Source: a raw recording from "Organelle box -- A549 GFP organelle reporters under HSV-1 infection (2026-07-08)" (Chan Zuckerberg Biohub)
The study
Live A549 human lung adenocarcinoma cells, each well carrying one GFP-tagged organelle marker, were left uninfected or infected with mCherry-tagged herpes simplex virus 1 at MOI 3, and imaged on a spinning-disk confocal every 3 h. The collection lets organelles be compared with and without infection.

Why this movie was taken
It is one uninfected control field (well D1), one of 18 control fields with this marker, alongside 32 infected ones; it was not chosen for what it shows. Four panels show the same field. Top left: GFP-SEC61B (endoplasmic reticulum), a maximum projection that may not span the full cell depth. Top right: label-free phase, one plane. Bottom left: the channel for the virus's mCherry, which fills infected cells, one plane. Bottom right: Hoechst (DNA), one plane. Seven frames: 0, 3, 6, 9, 12, 15 and 18 h, timed from virus addition to the infected wells. 0.351 µm per pixel. Fluorescence is reduced in size, with fixed contrast and gamma 0.7; the brightest parts can saturate. Bleaching, drift and focus are uncorrected. Cells can move, divide or detach unseen between frames. Fields of one well may overlap.

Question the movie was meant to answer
Without virus, what do the cells, their SEC61B signal and their nuclei look like over 18 h, and what, if anything, changes?

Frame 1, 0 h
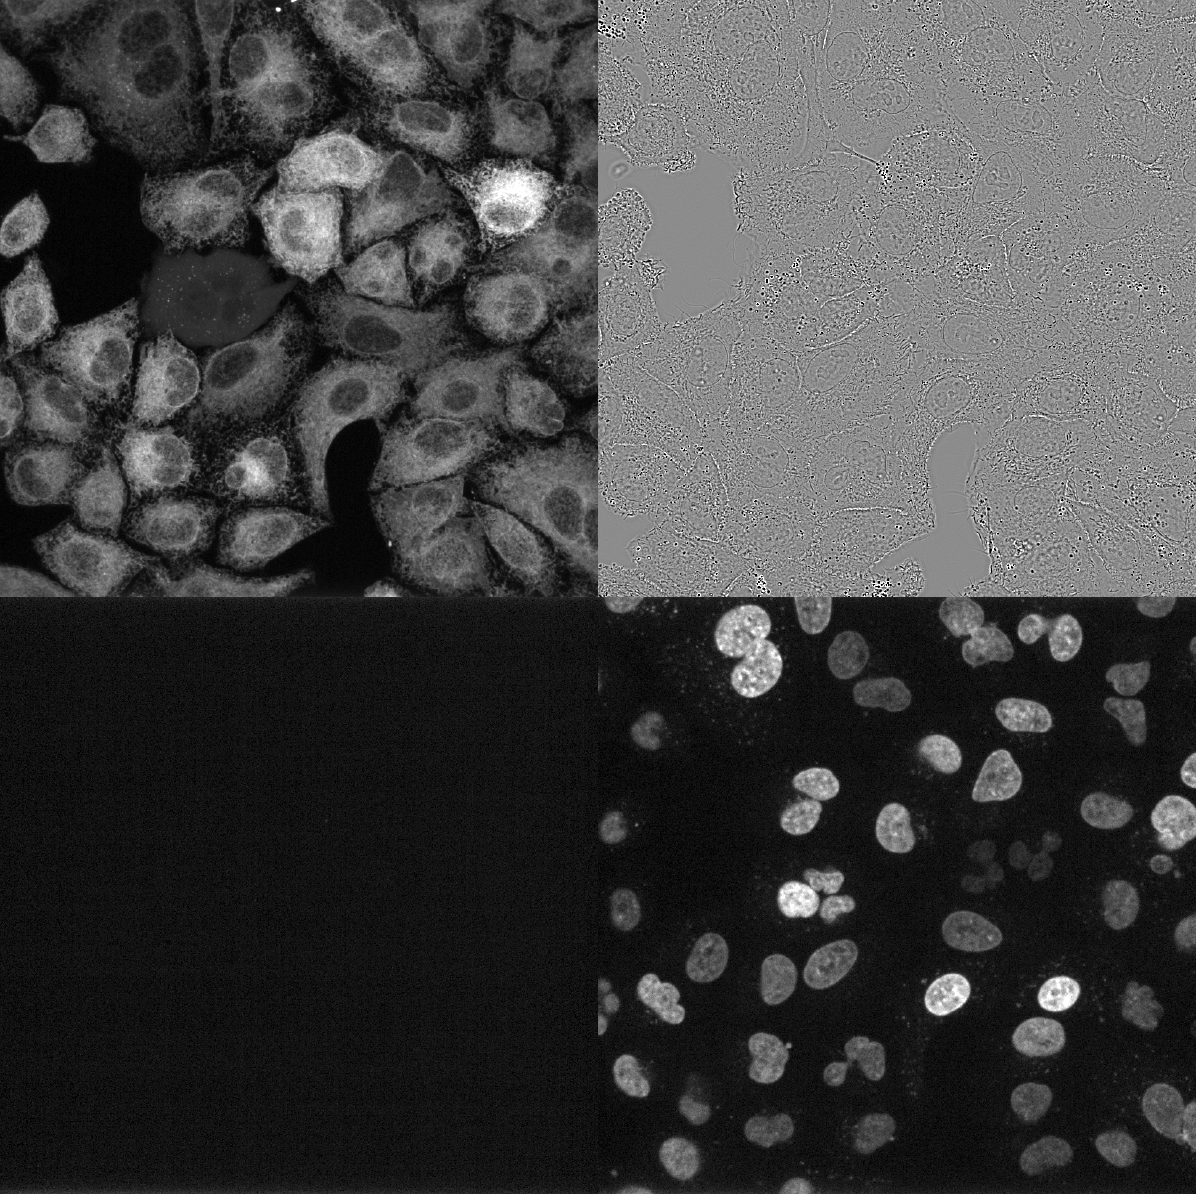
These are A549 lung carcinoma cells growing as a nearly confluent epithelial sheet with a few cell-free gaps. SEC61B is a subunit of the translocon, the channel that passes newly made secretory and membrane proteins into the ER, so its GFP tag outlines the ER membrane. Herpes simplex virus depends on this membrane system and the nuclear envelope to make glycoproteins and move capsids out; this uninfected field shows what the cells do on their own over 18 h.

At the start the ER looks intact: it is dense around the nucleus, continuous with the nuclear envelope, which shows as a rim, and opens into a looser network toward the cell edges. Marker level differs widely between neighbours. A patch beside the large gap has only a faint, even haze with scattered puncta and no network, so it probably lacks the tagged protein and shows autofluorescence.

Hoechst shows mostly smooth interphase nuclei, but several are lobed, paired or accompanied by small satellite bodies. Some could come from earlier faulty divisions, common in aneuploid cancer lines. The dim patch holds one bright round nucleus and two small lobed ones. Phase and the haze both show a border between the small two, so they are probably sister cells just out of mitosis, pressed against another cell, rather than one multinucleate cell. I see no clear mitotic figure. The mCherry channel is empty, as expected without virus.

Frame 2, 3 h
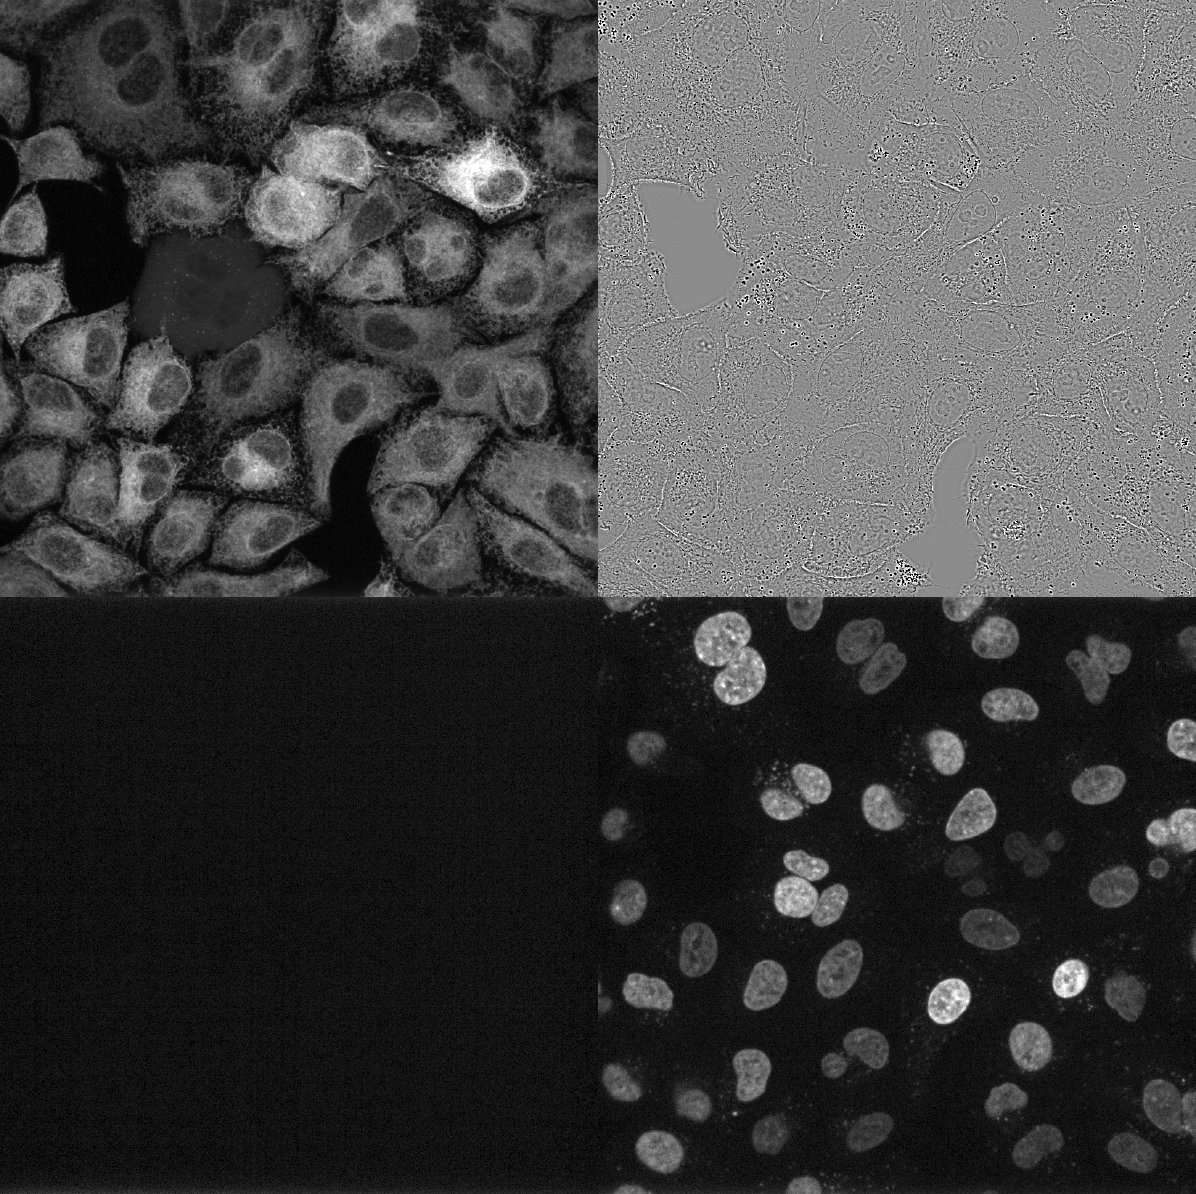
The cells are spreading and crawling into free space, as an unconstrained epithelial edge normally does. Over these 3 h the neighbours of the large gap flatten and extend into it, so it loses roughly 40% of its area, and an elongated cell now fills the small gap at the lower left. The narrow lower gap shrinks less, by about a quarter. The ER moves with its cells: it keeps its perinuclear density and peripheral network, while the brightest cell stretches it into a longer extension. The dim patch spreads but still shows no network.

Several nuclei that were lobed are now smoother ovals, including the small pair in the dim patch. For that pair this fits sister nuclei expanding after a recent division, and phase now shows borders running between all three of the patch's nuclei. Elsewhere the nuclear envelope may have relaxed as cells spread or recovered from handling; a shifted focal plane could contribute. This weakens my suggestion of faulty divisions for those nuclei, although persistent satellite bodies still fit it. I see no clear mitosis or death between frames, and the mCherry channel stays empty.

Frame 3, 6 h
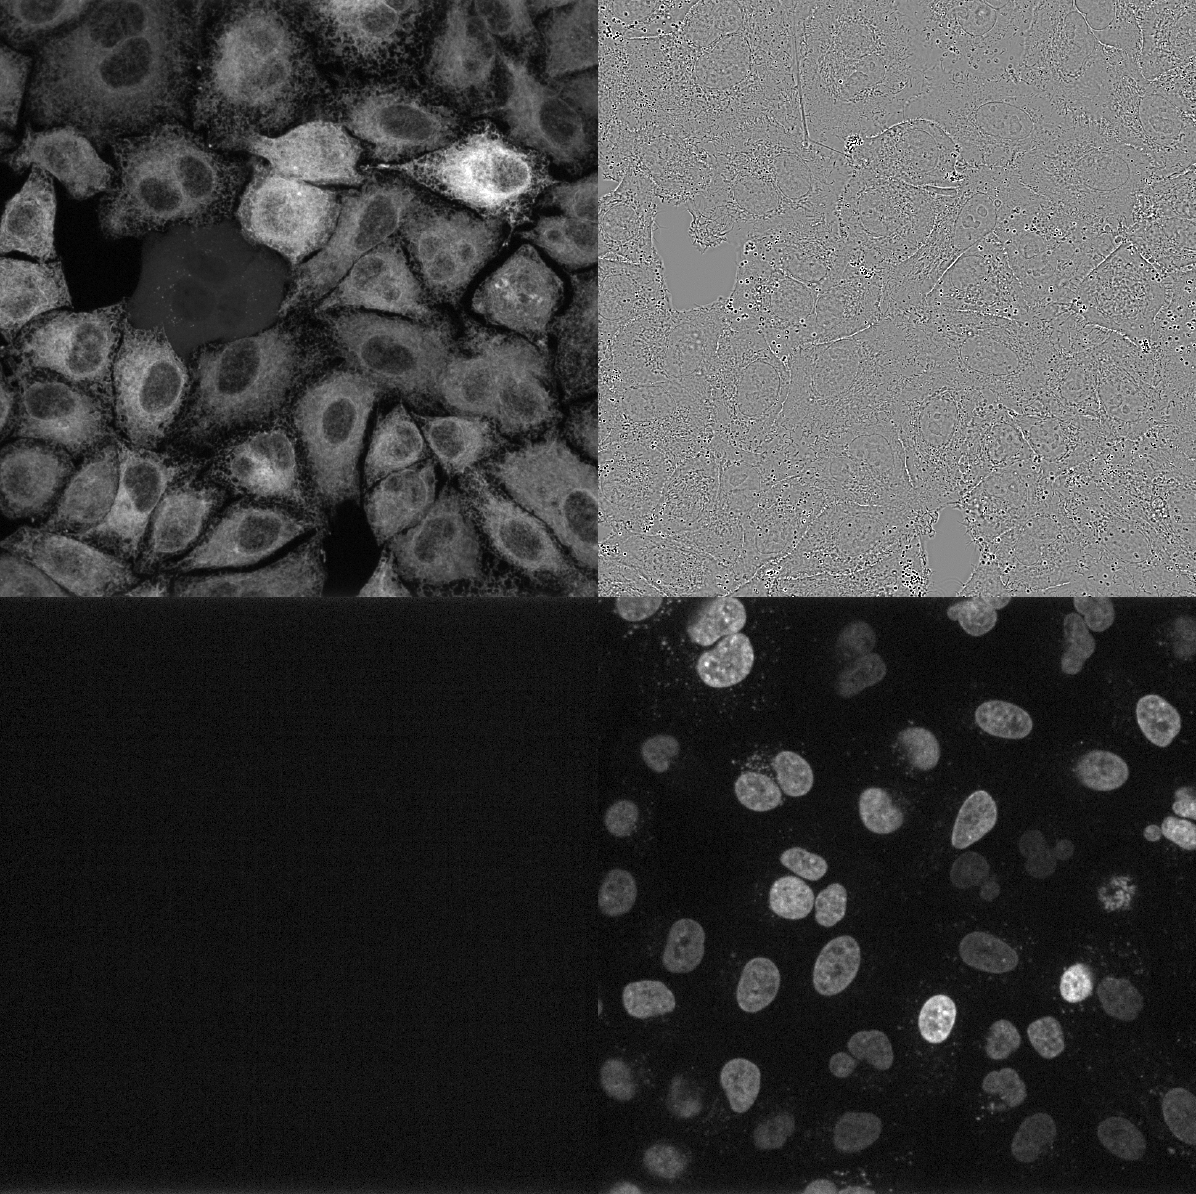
The sheet is now clearly proliferating. At right, a nucleus that was a smooth interphase oval at 3 h has resolved into a cluster of condensed chromosomes, probably prometaphase. Its cell has pulled in from its neighbours, and SEC61B has lost the clear nuclear rim and gathered into bright patches. This fits nuclear envelope breakdown, when envelope membrane merges into the ER and the ER is reorganised around the spindle; the projection cannot show the envelope's state directly.

Beside the lower gap, another cell probably divided unseen: its single nucleus is replaced by two smaller, similarly bright ones, each in its own compact cell with a perinuclear ER and nuclear rim, so the ER network has been inherited and rebuilt within 3 h.

Spreading continues. The lower gap loses about half its area and the larger one about a third. The dim patch keeps its three interphase nuclei, with borders between them in phase, so it is a group of touching cells. Paired nuclei elsewhere persist, which fits stable binucleate cells rather than ongoing fragmentation. The mCherry channel remains empty.

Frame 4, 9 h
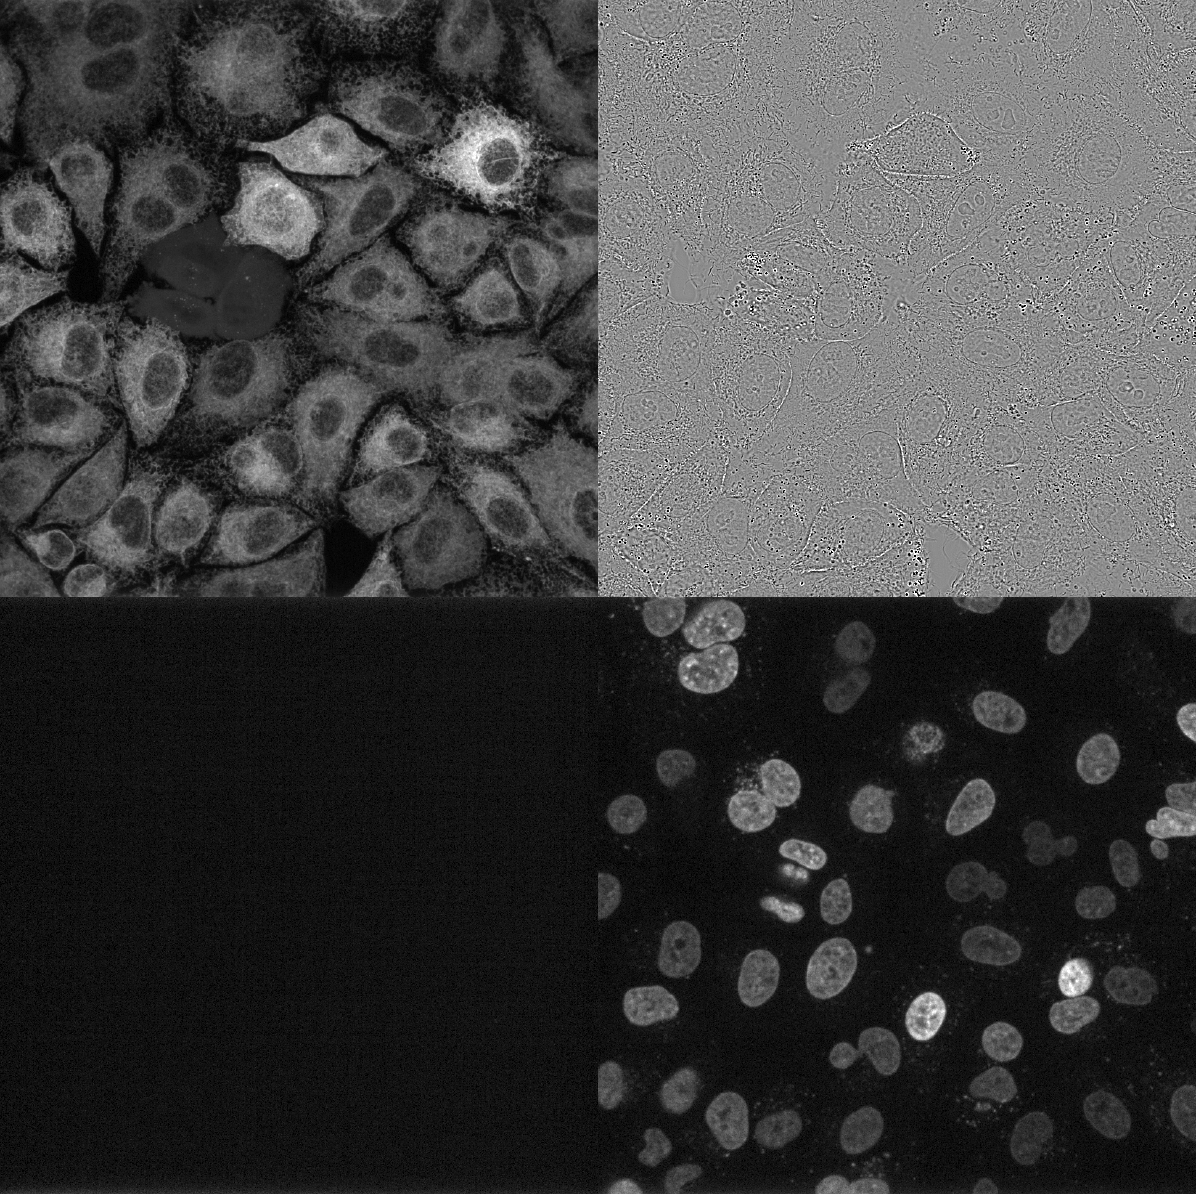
The sheet keeps dividing and closing. The cell in probable prometaphase at 6 h has become two daughters with smooth nuclei and SEC61B rims; the bright ER patches are gone. Mitosis, envelope reassembly and rebuilding of the ER network therefore finished within 3 h. At lower left, one nucleus has been replaced by two in small, compact cells, probably another unseen division. The earlier daughters beside the lower gap have moved apart.

In the dim group, the cell with the round nucleus is finishing mitosis. Two compact chromatin masses now lie in two small cell bodies with a dark cleft between them, which fits telophase with cytokinesis under way. The two neighbouring nuclei stay in interphase, as expected for separate unlabelled cells, and clear borders now part the haze. A bright-ER cell above has clumped chromatin, possibly early mitosis.

The large gap shrinks to a slit as bordering cells spread and extend into it. The brightest cell retracts its extension, and a SEC61B line crosses its nucleus, probably an envelope fold. mCherry stays empty.

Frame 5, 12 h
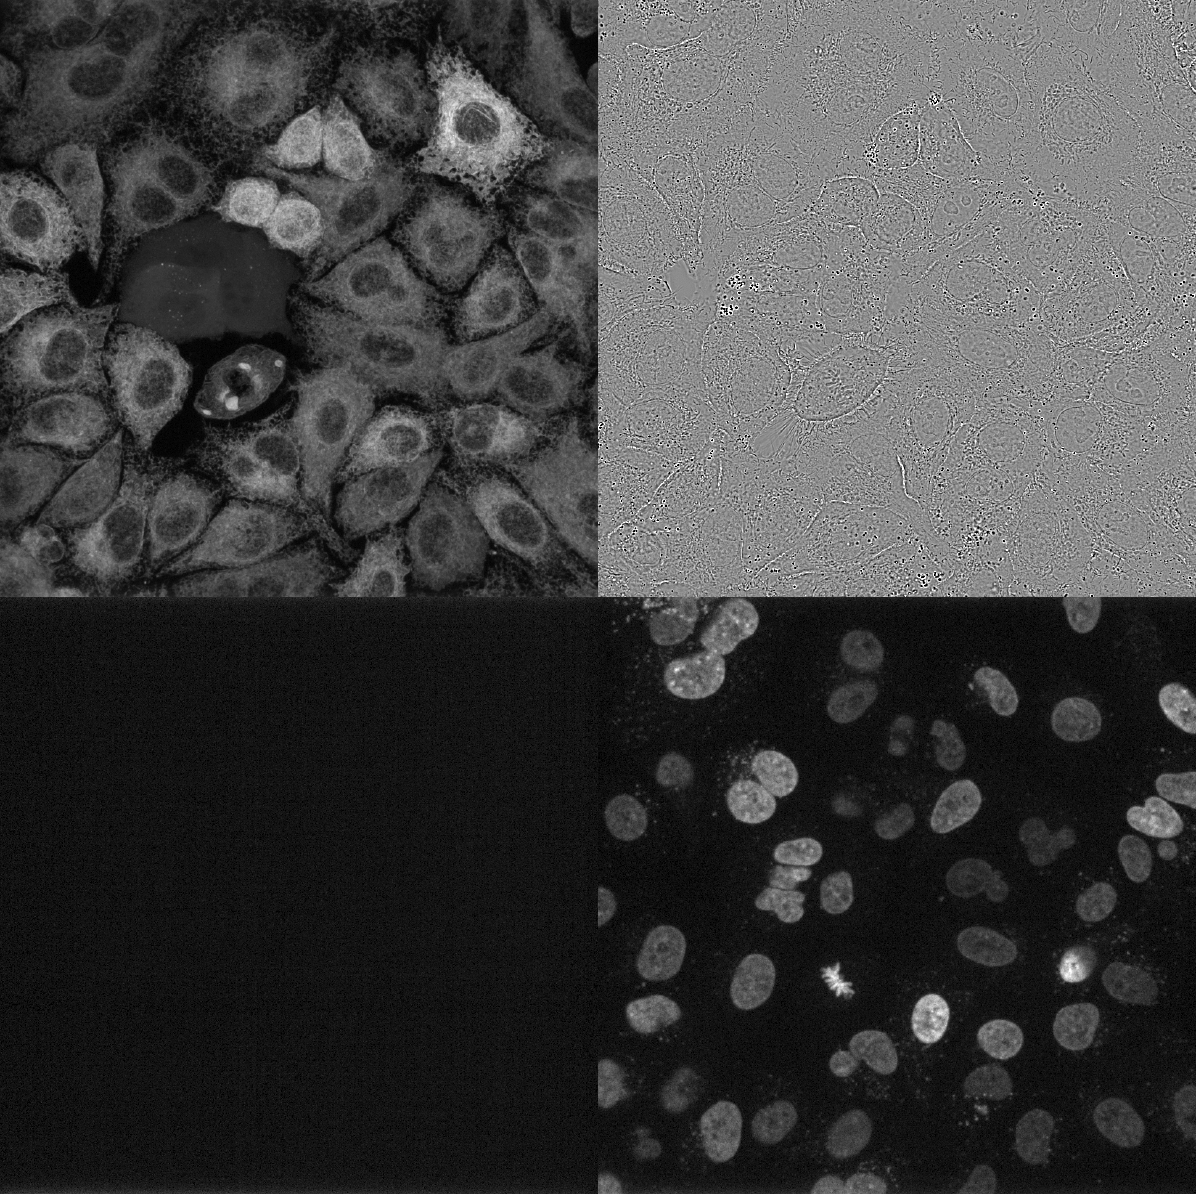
Division now dominates this sheet. Below the dim group, an interphase cell from 9 h has rounded partly, with condensed chromosomes aligned near its centre, probably at or near metaphase. SEC61B has lost its rim around the nucleus and leaves the chromosome region dark, as in other human cells, where the spindle sits in a zone cleared of ER (PMC9066052). The brightest patches border that dark zone, and smaller ones lie at the two ends of the cell. The cell's withdrawal opens spaces beside it, crossed by fine lines that are probably retraction fibres still anchoring it.

The bright-ER cell with clumped chromatin has become two daughters, supporting early mitosis at 9 h. A second bright-ER cell beside it has also become two compact, rounder daughters, so both shared their marked ER between progeny. The dim group's chromatin masses have decondensed into irregular nuclei, supporting late mitosis. The cleft between those daughters has closed as they respread, but a step in the haze still sets them off from their neighbours.

Spreading cells nearly close the lower gap. The brightest cell spreads again and keeps its nuclear lines, now at least two, so the probable envelope folds have lasted 3 h. mCherry stays empty.

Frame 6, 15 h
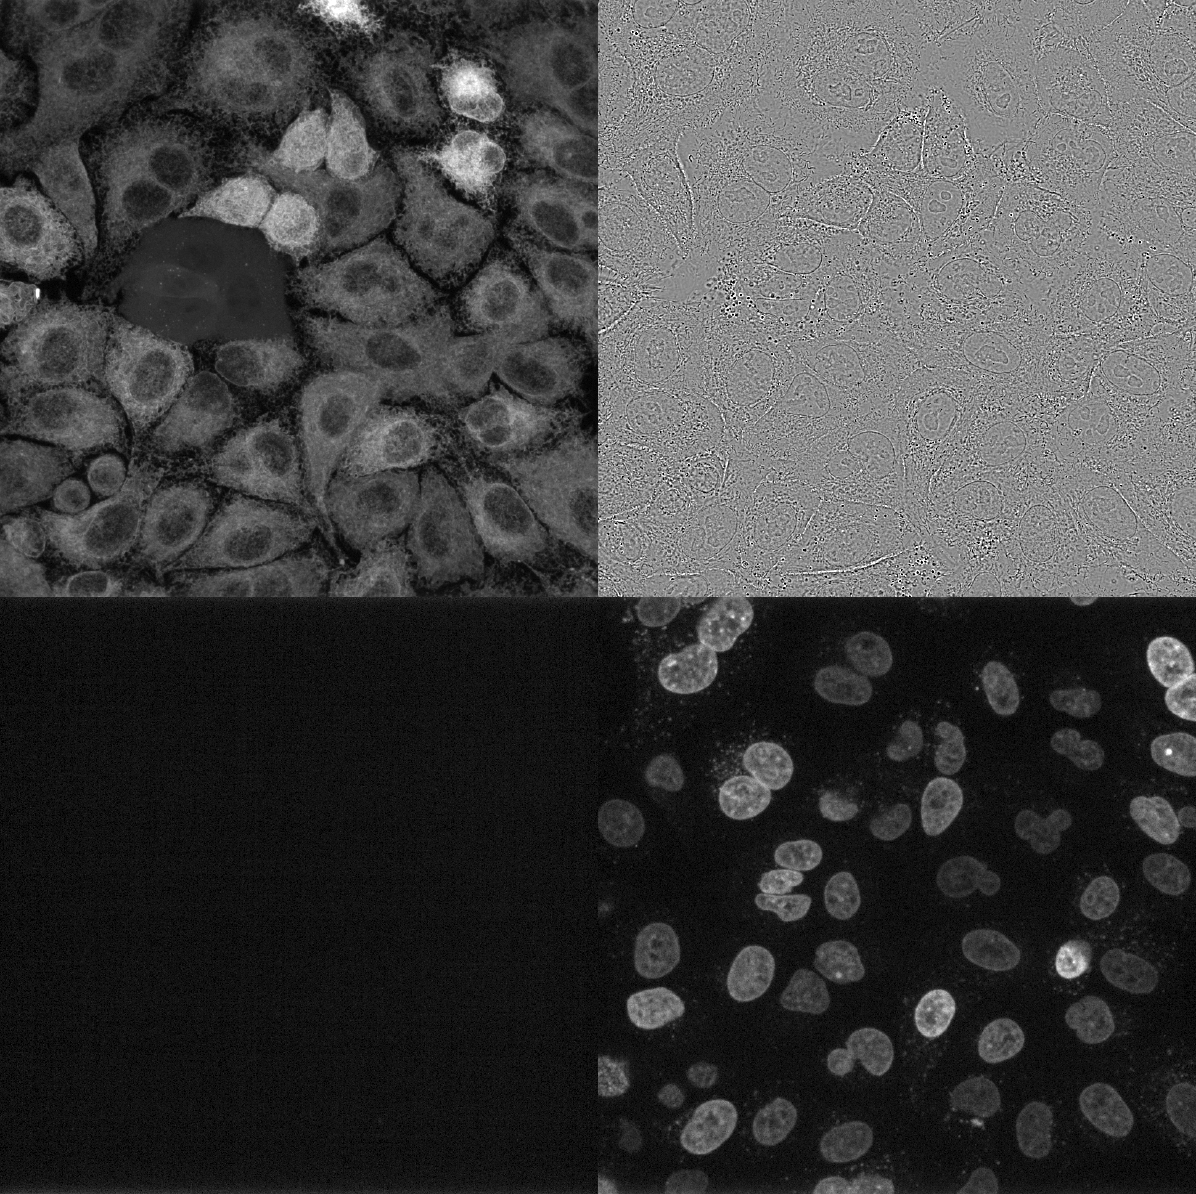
Division continues, and each new pair of cells rebuilds the same ER layout. The cell near metaphase at 12 h has become two daughters with decondensed, slightly angular nuclei, SEC61B rims and a network out to their edges. They have spread enough to close the spaces it opened when rounding, so ER rebuilding and reattachment both fit within 3 h.

The brightest cell also divided unseen. It is replaced by two compact daughters that are still very bright, so the marked ER was shared rather than left with one. Their lobed nuclei probably reflect recent reassembly. At lower left, two small round cells replace one, probably another division before respreading.

The dim group's irregular nuclei have smoothed into closely apposed bodies, continuing recovery after mitosis. The haze and phase both show a border between them, so cytokinesis probably succeeded. By contrast, the three-lobed nucleus at right is unchanged, suggesting a lasting abnormality. A small nucleus nearby, about three times brighter in Hoechst than its neighbours, has stayed in this state since the start. That is too long for mitosis or a passing collapse, so it is probably a stable interphase state. mCherry stays empty.

